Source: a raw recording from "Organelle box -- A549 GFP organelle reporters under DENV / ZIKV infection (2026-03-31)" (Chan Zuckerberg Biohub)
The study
Live human A549 lung adenocarcinoma cells, each well carrying one GFP-tagged organelle marker, were imaged in 3D every 6 h on a spinning-disk confocal, either uninfected or after dengue or Zika virus was added.

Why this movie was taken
It is one field of many in a systematic collection, not chosen for what it shows; it may be uneventful. It comes from dengue well C3. Left panel: GFP-tagged EEA1, an early endosome marker, as the archive's maximum projection, which may not span the full cell depth. Right panel: label-free phase of the same field, one plane. Scale 0.352 µm per pixel. There are only 4 frames, at 0, 6, 12 and 18 h after the first; filming began a few hours after virus was added, exact delay and dose not given. No channel reports which cells are infected. Cells can move, divide or detach unseen between frames. Fluorescence is reduced in size, with gamma 0.7 and fixed contrast; the brightest parts can saturate. Bleaching, drift and focus are uncorrected. Companion movies show other fields of this well, a Zika well and two uninfected wells; fields of one well may overlap and are not independent replicates.

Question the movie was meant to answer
Do the EEA1 signal and the shape, number or arrangement of the cells change over 18 h in the dengue well, and if so, how does this compare with the uninfected and Zika wells?

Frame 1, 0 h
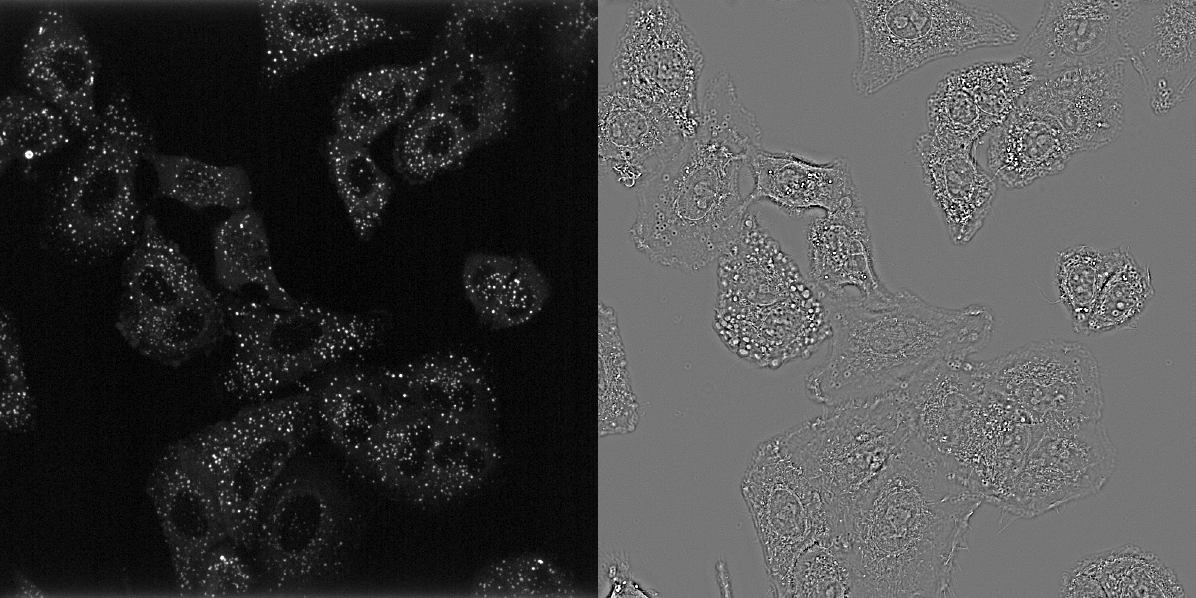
These A549 cells are running ordinary early endocytic traffic, with no obvious collective damage. EEA1 is a long tether that Rab5 and the lipid PI3P recruit from the cytosol onto early endosomes, where it helps incoming vesicles dock and fuse. Tagged EEA1 therefore shows two pools: discrete endosomes, and a cytosolic haze that outlines dark nuclei. Here each cell holds many separate puncta, spread from around the nucleus into the lamella, with no single collapsed cluster or widespread swollen rings. The haze differs between cells, probably through expression level and cell thickness.

From other work, dengue enters by clathrin-mediated endocytosis, passes through Rab5 endosomes and fuses mostly from late ones (PMC2592694), then replicates on ER membranes. The experiment asks whether infection later alters endosomes or cell survival. Since virus was added hours ago, this is not a pre-infection baseline, and no puncta can be called virus-carrying.

The cells form subconfluent islands, mostly flat and well attached, with room to spread. One unit with two EEA1-dark nuclei, either two cells or a binucleate one, is covered in round, refractile bodies in phase. Along its margin these bodies bulge outward and carry about twice the EEA1 haze of the margin between them, so they are probably cytosol-filled blebs of the cell surface; lipid droplets or endosomal vacuoles would exclude the haze. A compact, isolated pair may be recent daughters. Neither state identifies infection.

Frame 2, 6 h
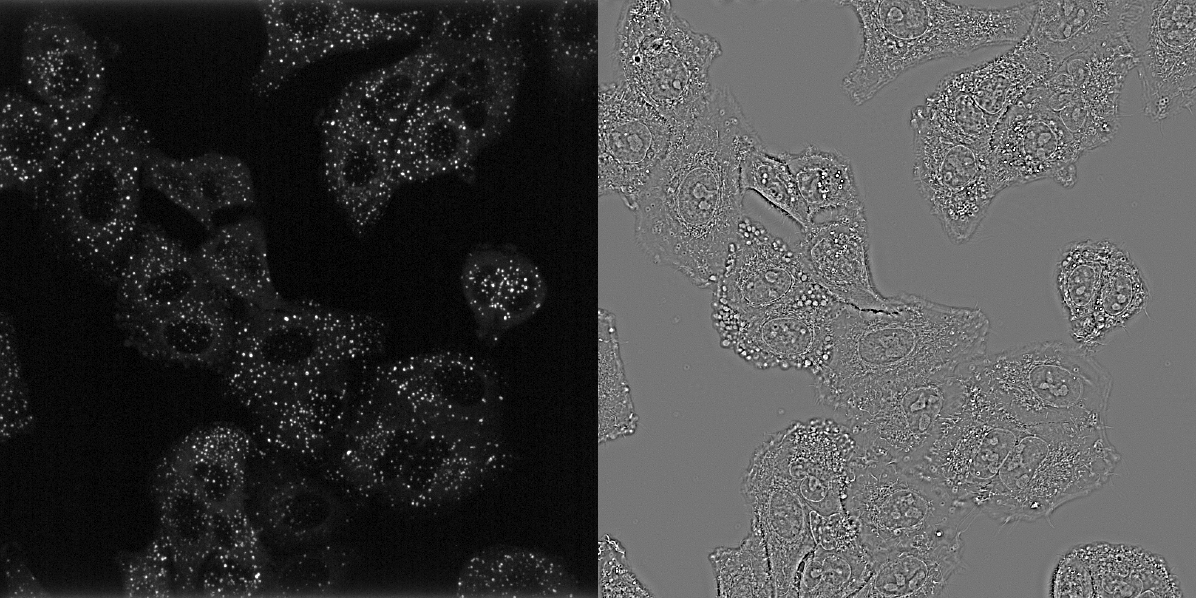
The cells spend these six hours moving and re-sorting contacts while early endosomal traffic stays broadly intact. EEA1 still marks many separate puncta across the cytoplasm, with its haze retained, so Rab5/PI3P-dependent recruitment is probably continuing; individual endosomes cannot be followed over this gap.

The lower island, a broad sheet before, has split into a compact, taller group and flatter neighbours, while the central cells have closed ranks. This fits A549 migration and changing adhesion, without needing a viral effect. In the small cell above the centre, two nuclei are now evident where one cell seemed present, so it may have divided unseen.

The bleb-covered unit has spread, and its two nuclei now stand well apart in phase. Its refractile bodies have withdrawn to the outer border, where they still carry more EEA1 haze than the margin between them, as cytosol-filled blebs would. The isolated pair stays compact, its bright endosomes gathered centrally. No widespread rounding or loss appears, which neither shows nor excludes infection.

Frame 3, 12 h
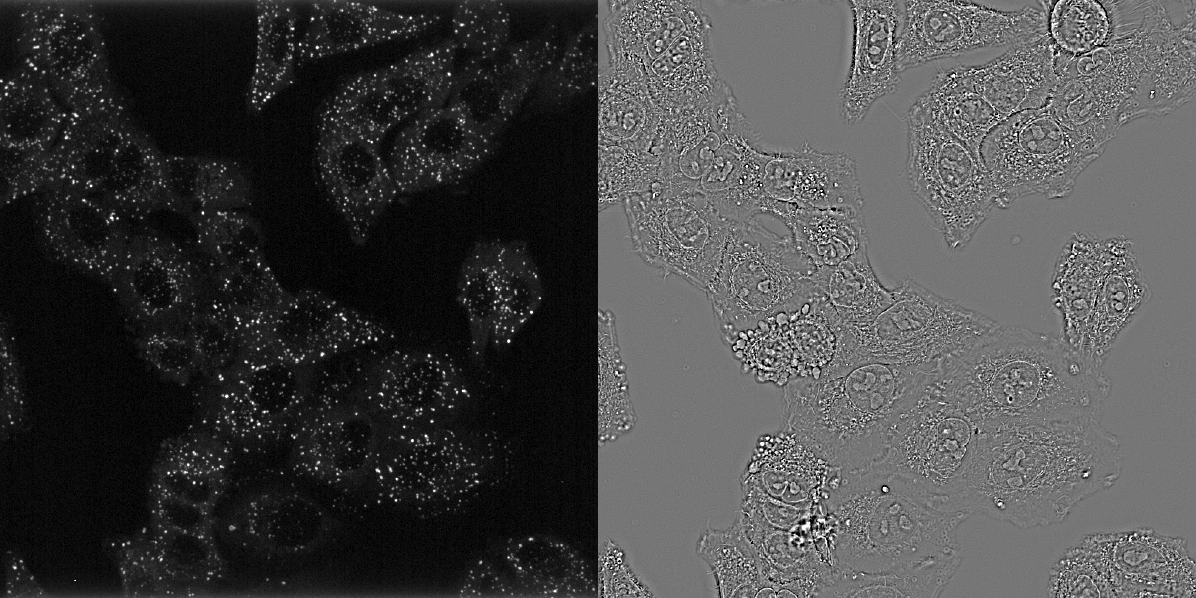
The population is now visibly dividing as well as spreading, while early endosomal traffic continues. In the central chain and the group below it, about 11 nuclei have become about 14, through unseen divisions or cells moving in. At the upper right one cell has rounded up on retraction fibres, and EEA1 haze fills its interior at about 80% of the peripheral level, with no dark nucleus. That is what nuclear envelope breakdown would produce, so mitosis is much likelier than detachment. Its EEA1 puncta remain separate.

The bleb-covered unit now looks like cells in different states. The upper cell is flat and clear of refractile bodies. The lower part is crowded with larger ones and holds two small EEA1-dark nuclei where one larger nucleus lay before, so the lower cell has probably divided. Cells are known to bleb during cytokinesis and while spreading (PMC6391022), which would explain the crowding without viral stress. EEA1 there stays as small puncta around the nuclei.

The isolated pair has grown about a quarter in area and put out a process. Its endosomes spread roughly in proportion and still concentrate along the border between the two nuclei. In the lower island, a refractile cluster has appeared on the compact cells without matching EEA1, perhaps blebbing, death or attached debris. None of these local changes identifies dengue infection.

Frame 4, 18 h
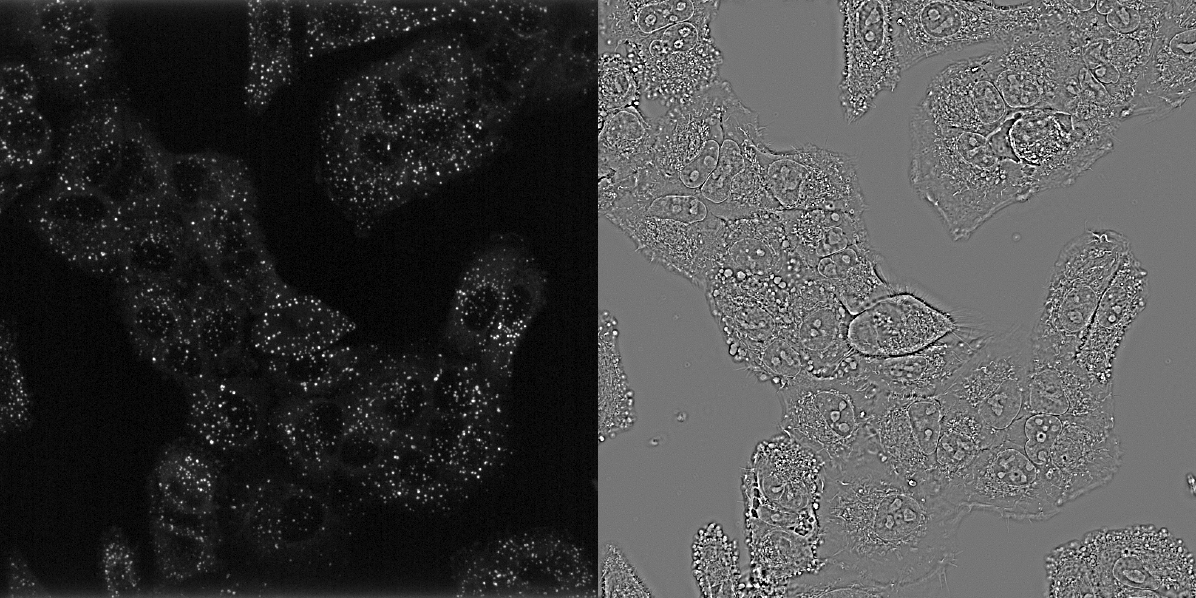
The A549 population keeps growing and rearranging, and its early endosomes stay dispersed. The wedge-shaped cell at the island's edge has drawn in with a sharp phase border. EEA1 haze in its middle has risen from under 20% of the cytoplasmic level at 12 h to nearly 80%, leaving only a faint dim bar where condensed chromosomes could exclude protein. This fits mitosis, after the nuclear envelope breaks down. Simple thickening is less likely, because other compact cells keep dark nuclei. Its puncta lie mostly toward the periphery, in line with reports that EEA1 endosomes stay dispersed in mitotic cytoplasm and are not moved within the spindle (PMC6163544).

The cell rounded at 12 h is no longer round, and flat cells occupy its area, so it has probably divided and respread. In the upper island a previously flat cell has contracted behind a sharp border but keeps an EEA1-dark nucleus, so it has thickened without nuclear breakdown. The lower central group shows about eight nuclei where there were four, from unseen division or cells moving in. The once-isolated pair has elongated to touch this group.

The blebbing lower cells have flattened and their bodies lie more openly, many along the borders. The cluster on the compact cells has shrunk to a patch. Both changes argue against those cells having died. Blebs have not declined overall, because they now line other cells at the field's margins and the compact group's border.

No field-wide EEA1 collapse, swelling or cell loss is visible over 18 h. Infection remains unknown.

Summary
EEA1, recruited by Rab5 and PI3P, tethers incoming vesicles at early endosomes. Its tagged form marks these as puncta over a cytosolic haze that interphase nuclei exclude. At 0 h, hours after virus addition, A549 cells in subconfluent islands carried many dispersed puncta. By 6 h the lower island had split into a compact group and flatter neighbours, and one small cell showed two nuclei, possibly after an unseen division. By 12 h one cell had rounded with haze filling its interior, fitting mitosis, and a bleb-covered cell had probably divided. By 18 h the rounded cell had given way to flat cells, nuclei in the lower central group had risen from four to about eight, the isolated pair had reached that group, and a wedge-shaped cell was probably in mitosis. Refractile, haze-containing blebs came and went on different cells. Puncta persisted throughout, so EEA1 recruitment probably continued, though cargo uptake and fusion were not measured.

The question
Cell arrangement and number clearly changed. Nuclei in the central chain and lower group rose from about 10 to 11, 14 and 18 over the four frames, by division and perhaps immigration, and cell-covered area rose from about 45% to 55% of the field. EEA1 stayed punctate and dispersed, at about 72 puncta per 1000 µm² at 0 h and 65 at 18 h, with median punctum brightness about 11% lower at the end.

The companion fields examined, one more dengue, two uninfected and two Zika, behave much alike. Cover rose in every one, all kept dispersed puncta at about 68 to 81 per 1000 µm², and the uninfected cells also rounded, divided and carried refractile blebs. Puncta density fell slightly in the dengue and uninfected fields and rose slightly in the Zika fields. Brightness changed between about 7% down and 9% up in the companions. The small dimming here is therefore not evidence of a dengue effect, given one well per virus, few fields, uncorrected bleaching and focus, and unknown projection depth. No dengue-specific change is detected; with infection unmarked and 0 h not a pre-infection baseline, an effect is not excluded.

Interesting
1. Refractile bodies that might pass for lipid droplets or vacuoles carry EEA1 haze, about twice that of the margin between them at 0 and 6 h, so they are probably surface blebs. They crowd a cell at 12 h that now holds two small nuclei, relax there by 18 h and appear on other cells. Uninfected cells show them too, so they are not a sign of infection. Confidence is fairly good for cytosol-filled bulges and moderate for the link to division. A membrane dye and DNA label imaged every few minutes would test both.

2. At 18 h the wedge-shaped cell's dark nucleus fills with haze while its puncta persist, and the cell rounded at 12 h shows the same. EEA1 thus probably stays on endosomes through early mitosis. Confidence is good, though without a DNA label it is not proven. Full z-stacks with a DNA label would decide.

3. The isolated pair roughly doubles in area and elongates over 18 h, and its endosomes spread in near proportion to the cells. Cell spreading alone could explain their wider distribution, with no separate redistribution needed. This is one pair. Micropatterned adhesion, with and without dynein inhibition, would separate cell shape from transport.

